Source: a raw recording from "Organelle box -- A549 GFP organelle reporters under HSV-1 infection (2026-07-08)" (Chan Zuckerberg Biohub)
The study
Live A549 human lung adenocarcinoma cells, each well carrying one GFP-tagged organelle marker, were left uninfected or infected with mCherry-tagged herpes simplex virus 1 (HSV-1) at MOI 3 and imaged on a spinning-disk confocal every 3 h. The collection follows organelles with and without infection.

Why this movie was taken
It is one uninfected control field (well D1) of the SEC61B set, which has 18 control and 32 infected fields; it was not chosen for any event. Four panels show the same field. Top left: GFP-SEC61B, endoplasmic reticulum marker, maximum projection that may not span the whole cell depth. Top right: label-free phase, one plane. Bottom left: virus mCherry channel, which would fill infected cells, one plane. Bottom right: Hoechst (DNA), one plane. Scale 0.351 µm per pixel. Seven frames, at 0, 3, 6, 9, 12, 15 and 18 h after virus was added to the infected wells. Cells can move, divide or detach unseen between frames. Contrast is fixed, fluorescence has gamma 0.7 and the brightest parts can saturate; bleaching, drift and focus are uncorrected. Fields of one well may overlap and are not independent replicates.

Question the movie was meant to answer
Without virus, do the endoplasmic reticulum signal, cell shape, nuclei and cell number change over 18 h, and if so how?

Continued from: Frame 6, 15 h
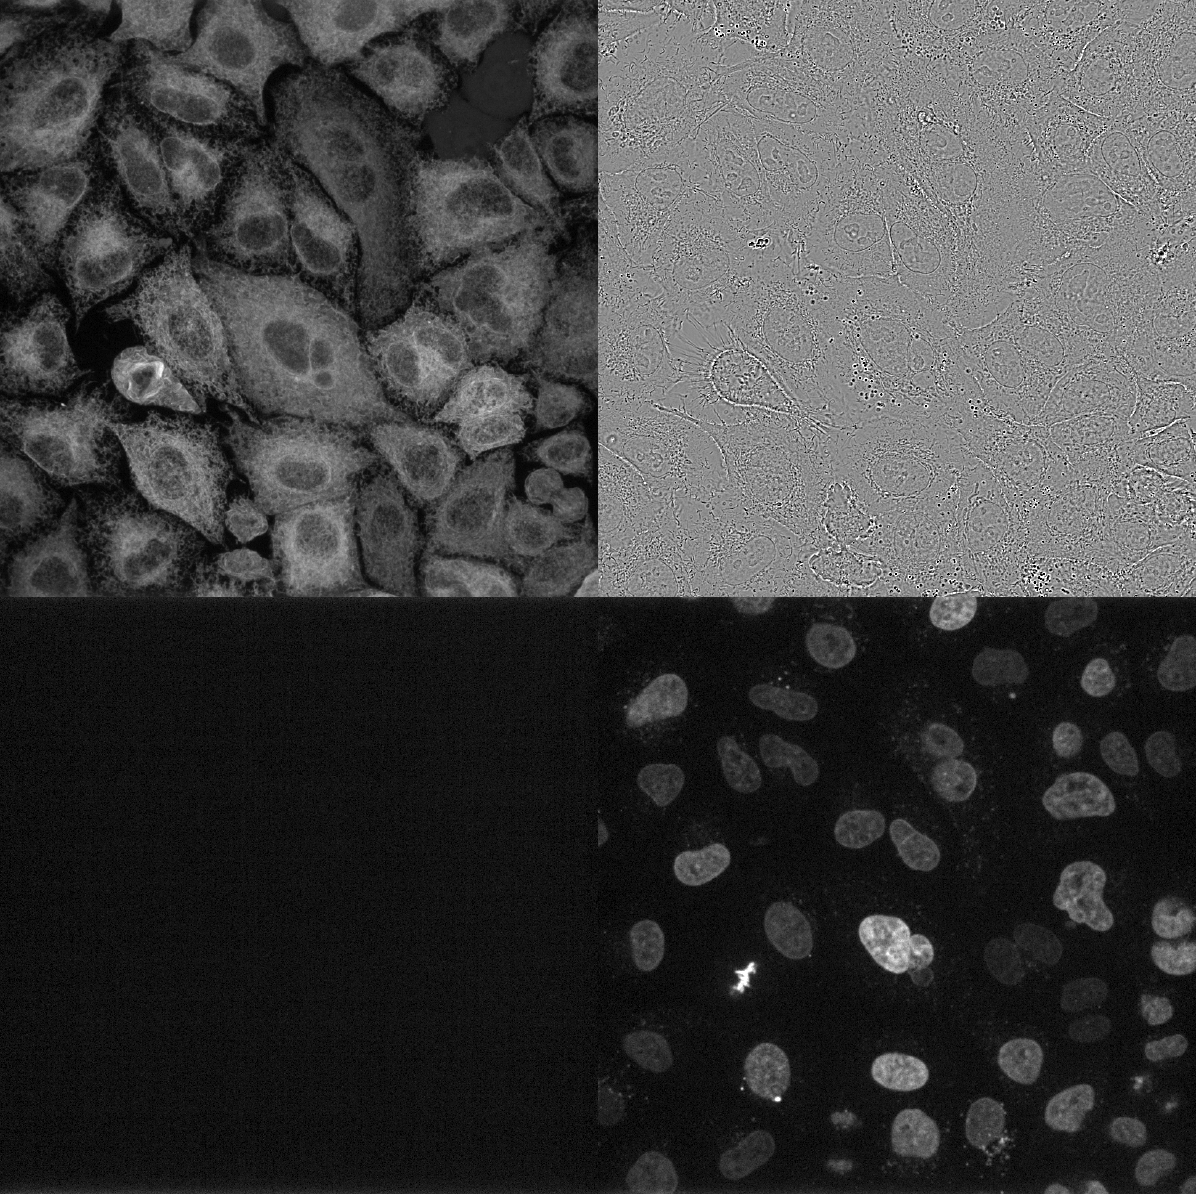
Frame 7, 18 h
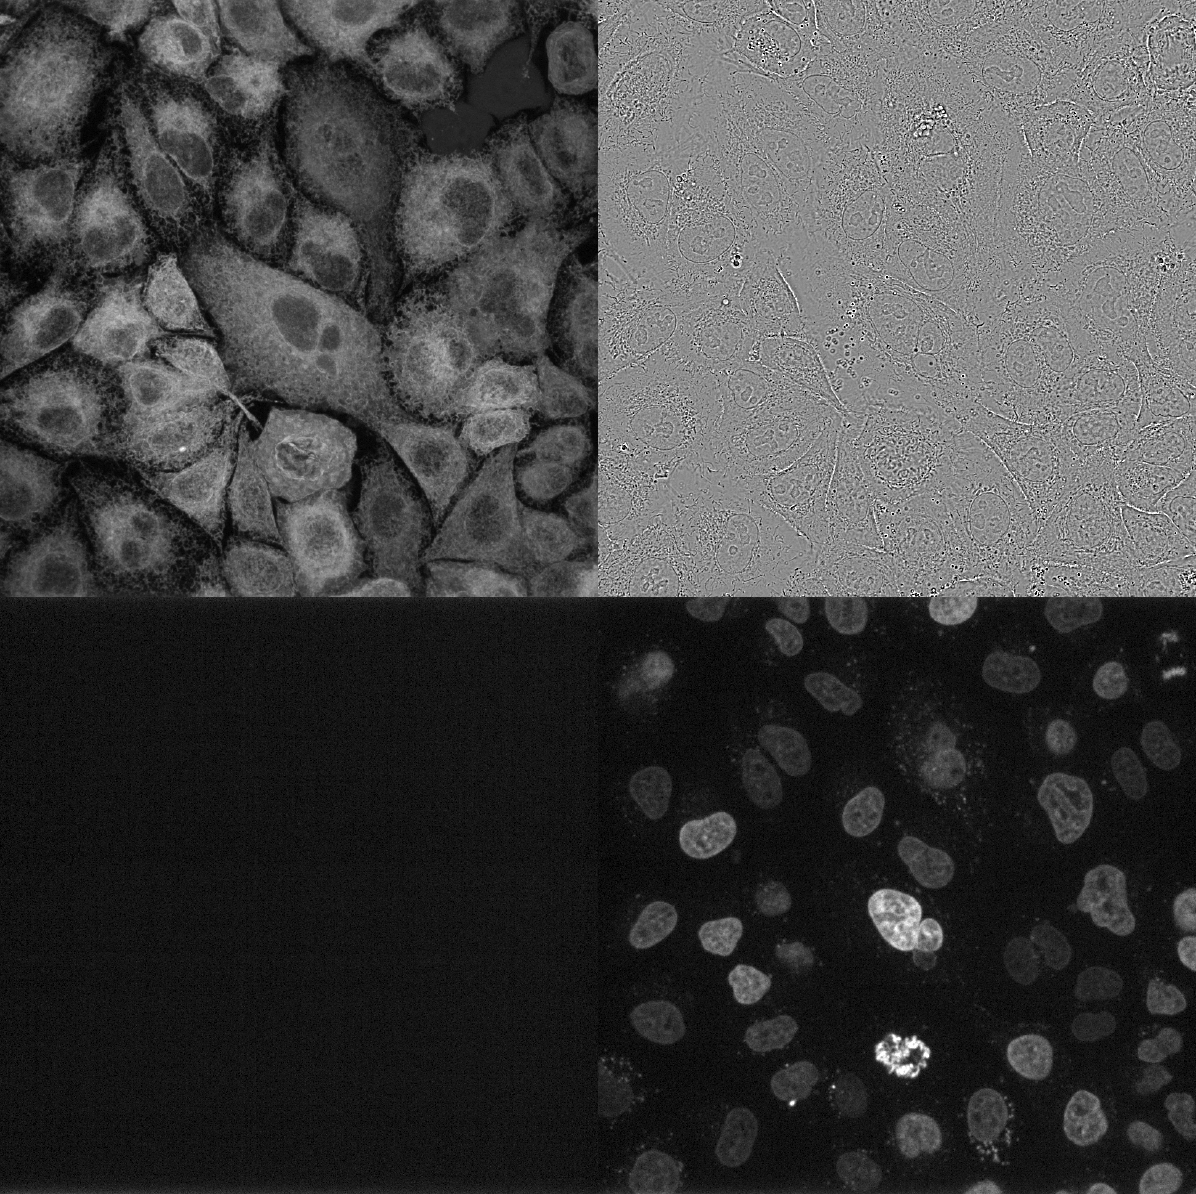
Without virus, division keeps crowding the sheet. The metaphase cell and two interphase neighbours have probably all divided: six small cells with compact nuclei now fill their area and its gap, though migration could blur the pairings. The waisted pair below has separated and spread.

Beside them, a spread interphase cell has entered prometaphase, its chromosomes condensed into a ragged ring. SEC61B folds surround and cross that region while the cell remains polygonal, so here ER reorganization precedes full rounding. At the upper right corner a rounded cell holds two separated DNA bars about 12 µm apart, probably anaphase.

The rounded pair near the right edge has flattened around intact nuclei. At the edge itself, the two bright nuclei left by the cell with the very large nucleus also remain intact, further favouring mitosis over death there. The bright multilobed nucleus has persisted for all 18 h, so it is not late apoptosis.

Over the movie, nuclei rise from about 42 to 59, while shape, nuclei and ER change mainly with division; interphase ER stays perinuclear and lacy. mCherry remains absent.

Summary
These A549 cells form a spreading, dividing sheet. Their ER, marked by SEC61B, is continuous with the nuclear envelope, dense around the nucleus and lacy in flat margins. At 0 h the cells are spread, with bare substrate between some groups. By 6 h a binucleate cell has rounded with its DNA in one plate. At 9 h two spread cells with unusually large, irregular nuclei, probably its daughters, occupy that clearing, while another cell has rounded. That cell appears to have re-spread by 12 h with two nuclei, probably after failed cytokinesis. Further mitoses follow: a probable prometaphase at 12 h, a plate and a waisted pair at 15 h, a prometaphase ring and probable anaphase at 18 h. At the right edge a cell with a very large nucleus pulls in and blebs at 12 h, and two intact nuclei lie there from 15 h, so it probably went through mitosis. Rounding cells compact their ER; three hold an unexplained bright SEC61B focus near the chromosomes, while the 15 h metaphase cell has membrane around a darker chromosome region. Spread cells regain lacy ER. Division and migration largely close the gaps. No death is confirmed, and mCherry stays absent.

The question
Largely answered for this field. Segmented nuclei rise from about 42 to 59 between 0 and 18 h, although some cells are binucleate and others cross the field edge. Area without detectable ER falls from about 24% to 4%, so the sheet becomes crowded, with smaller cells where divisions cluster. Shape, DNA and ER change most clearly with mitosis: rounding, condensed DNA and compact ER at 6, 9, 12 and 15 h, and ER folds around prometaphase chromosomes at 18 h. Median nuclear area stays near 170 to 200 µm², while median Hoechst intensity falls by about a third, as it also does in another field of this well; division, bleaching and focus could all contribute. Summed SEC61B signal rises only about 10% while nuclei rise about 40%, so signal per nucleus falls by roughly a fifth, without correction for bleaching or depth. Interphase ER shows no collapse or progressive reorganization in any frame. One infected field goes the other way: cell-free area grows from about 40% to 64%, nuclear count does not rise, and mCherry is clear by 9 h. One control field at 3 h intervals cannot give a division rate or exclude unseen deaths.

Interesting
1. Doubled genomes have different fates. One binucleate cell probably divides at 6 to 9 h, while the elongated one in the upper sheet keeps two nuclei throughout. It may be arrested or simply cycling slowly. Persistence is clear; arrest is a guess. Test with FUCCI, p21 staining and frames every 5 min.

2. The bright multilobed nucleus belongs to a multinucleate cell: by 6 h a large nucleus and two smaller DNA bodies are visible in one broad, undivided cell, and they persist to 18 h. The cluster's outline grows from about 310 to 510 µm². At 0 h it was more compact, so it may have just left a faulty mitosis. The multiple nuclei are fairly certain; their origin is not. Test with H2B imaging, lamin and centromere staining.

3. Hoechst-positive puncta lie outside nuclei in several cells from 0 h and become more conspicuous beside one lower nucleus by 18 h. They could be dye in lysosomes, mitochondrial DNA or mycoplasma. Their presence is clear; their identity is unknown. Test with LysoTracker, a mitochondrial marker, DNase on fixed cells and mycoplasma PCR.

